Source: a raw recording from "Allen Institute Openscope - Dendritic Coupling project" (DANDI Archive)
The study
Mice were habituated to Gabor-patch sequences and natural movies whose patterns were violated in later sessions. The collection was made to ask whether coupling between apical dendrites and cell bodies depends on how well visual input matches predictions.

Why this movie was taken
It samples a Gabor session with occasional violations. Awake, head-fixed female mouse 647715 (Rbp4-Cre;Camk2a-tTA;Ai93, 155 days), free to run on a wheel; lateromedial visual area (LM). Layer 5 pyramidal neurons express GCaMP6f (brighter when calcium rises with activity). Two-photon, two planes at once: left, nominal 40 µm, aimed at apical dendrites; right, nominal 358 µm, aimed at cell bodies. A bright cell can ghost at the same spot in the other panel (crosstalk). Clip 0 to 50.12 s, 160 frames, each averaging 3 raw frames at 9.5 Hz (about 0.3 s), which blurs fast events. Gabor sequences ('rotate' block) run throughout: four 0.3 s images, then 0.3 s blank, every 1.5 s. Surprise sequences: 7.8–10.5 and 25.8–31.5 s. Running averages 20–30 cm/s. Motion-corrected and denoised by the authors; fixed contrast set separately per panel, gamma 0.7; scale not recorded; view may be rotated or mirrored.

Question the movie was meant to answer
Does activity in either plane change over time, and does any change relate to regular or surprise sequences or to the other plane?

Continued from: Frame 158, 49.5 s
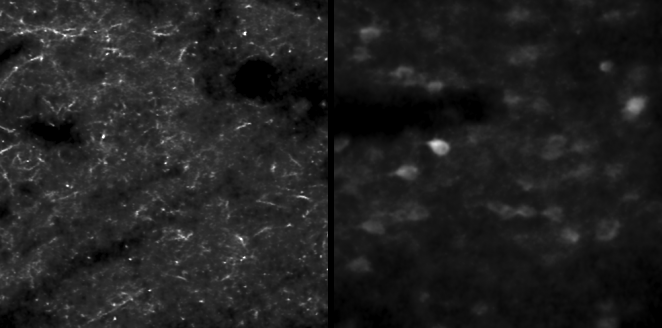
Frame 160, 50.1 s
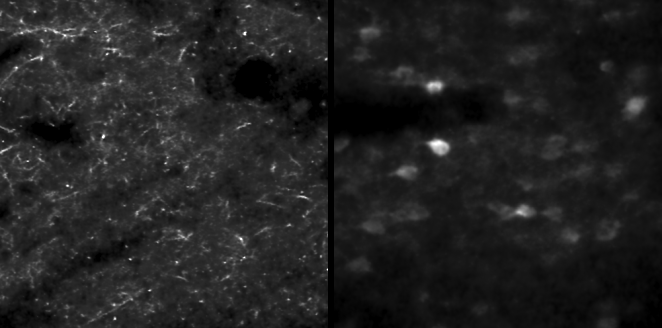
Three layer 5 neurons gain calcium together as the clip ends, again as a small subset rather than the population. The vessel-edge soma, across the long vessel from the often co-active pair, rises slightly at 49.8 s and flares at 50.1 s. In that same frame a mid-field soma in the lower row flares and the upper pair member, which had eased at 49.8 s, brightens again, so it is probably spiking anew. The lower pair member stays near baseline, once more out of step.

Brief shared drive could recruit these three, but chance overlap is possible. The tuft section barely changes, though their tufts may lie outside it. Over the whole clip, activity changes constantly in both planes without a consistent link to surprise. The planes are not unrelated: the field-edge fork and the mid-lateral soma were active together about five times, in regular and surprise sequences alike, while the large lateral soma often fired without the gap-side fork. No branch is physically traced to a soma, and two surprise periods are too few to show whether coupling depends on prediction.

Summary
Layer 5 pyramidal neurons receive mainly feedforward input near their cell bodies and much feedback input on their layer 1 tufts; backpropagating and dendritic spikes can link the two. Here GCaMP6f reports calcium in both compartments, although no branch is traced to a soma.

Somata fired in small, shifting groups throughout. Two neighbours beside the long vessel flared together at 6.9, 10.1, 11.7, 17.7, 35.3 and 48.9 s. The large lateral neuron fired repeated bouts, at 7.6, 12.6, 14.8, 18.0, 23.0–24.3, 38.8, 41.9, 44.1 and 47.0 s. The broadest somatic co-activation built up at 33.7–34.0 s and broke up within a second.

Tuft events were sparser and often filled whole branches: the field-edge fork at 8.8–9.5, 12.9–13.2 (partly), 25.2, 31.2 (one arm) and 38.8 s; vessel-side branches at 10.4 and 22.4 s; corner and distant branches at 10.7–11.0 s; and the gap-side fork at 12.3–12.6 and 41.6 s, weakly at 14.8 s. Every field-edge fork event came with a rise in the mid-lateral soma.

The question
Partly answered. Activity clearly changes over time in both planes. No consistent relation to surprise appears: somatic activity was equal in surprise and regular sequences, and tuft activity was higher in surprise mainly because of the 10.4–10.7 s event, no more than shifting the surprise times would often give (about 1 in 11). Strong tuft events at 12.3, 22.4, 25.2, 38.8 and 41.6 s began in regular sequences, and the broadest somatic event followed surprise by over two seconds. The planes are related. The field-edge fork and mid-lateral soma traces correlate at 0.80 with the soma about 0.3 s later (at most 0.23 after shifting one trace in time), in both kinds of sequence. Other somata often flare without visible tuft events (17.7, 34.0, 47.0 s). Two surprise periods, running reported only as 2.5 s means and untraced branches prevent any conclusion about prediction-dependent coupling.

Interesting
1. The vessel-side pair often fires together (correlation 0.57, at most 0.36 after time shifts), but the upper cell also flares without the lower (12.9, 15.8, 38.8 s). They may share input but differ in excitability or other inputs. Moderate confidence in the co-activity, low in its cause. Test: regress out running and stimulus over the full session, then make paired recordings.

2. Tuft sites and the somata active with them are separated by nearly the same offset: field-edge fork with mid-lateral soma, gap-side fork with large lateral soma, corner branches with top-margin soma. Apical dendrites that climb obliquely would do this; a second LM recording of this mouse shows an offset to the same side, an AM recording one to the opposite side. Moderate confidence that the first pair is one cell, low for the others, since the large lateral soma also fired without its fork. In V1 many somatic events likewise fade before the tuft (PMC6974354). Test: trace sparsely labelled neurons through depth and image both sites faster to see which leads.

3. The large lateral neuron's calcium halved in about 0.5–0.7 s after short bouts, like the small lateral soma's, but took 1.3–1.5 s after stronger or longer ones. Sustained spiking explains this better than a fixed difference in subtype or indicator buffering. Moderate confidence in the difference, low in its cause. Test: cell-attached recording during imaging.

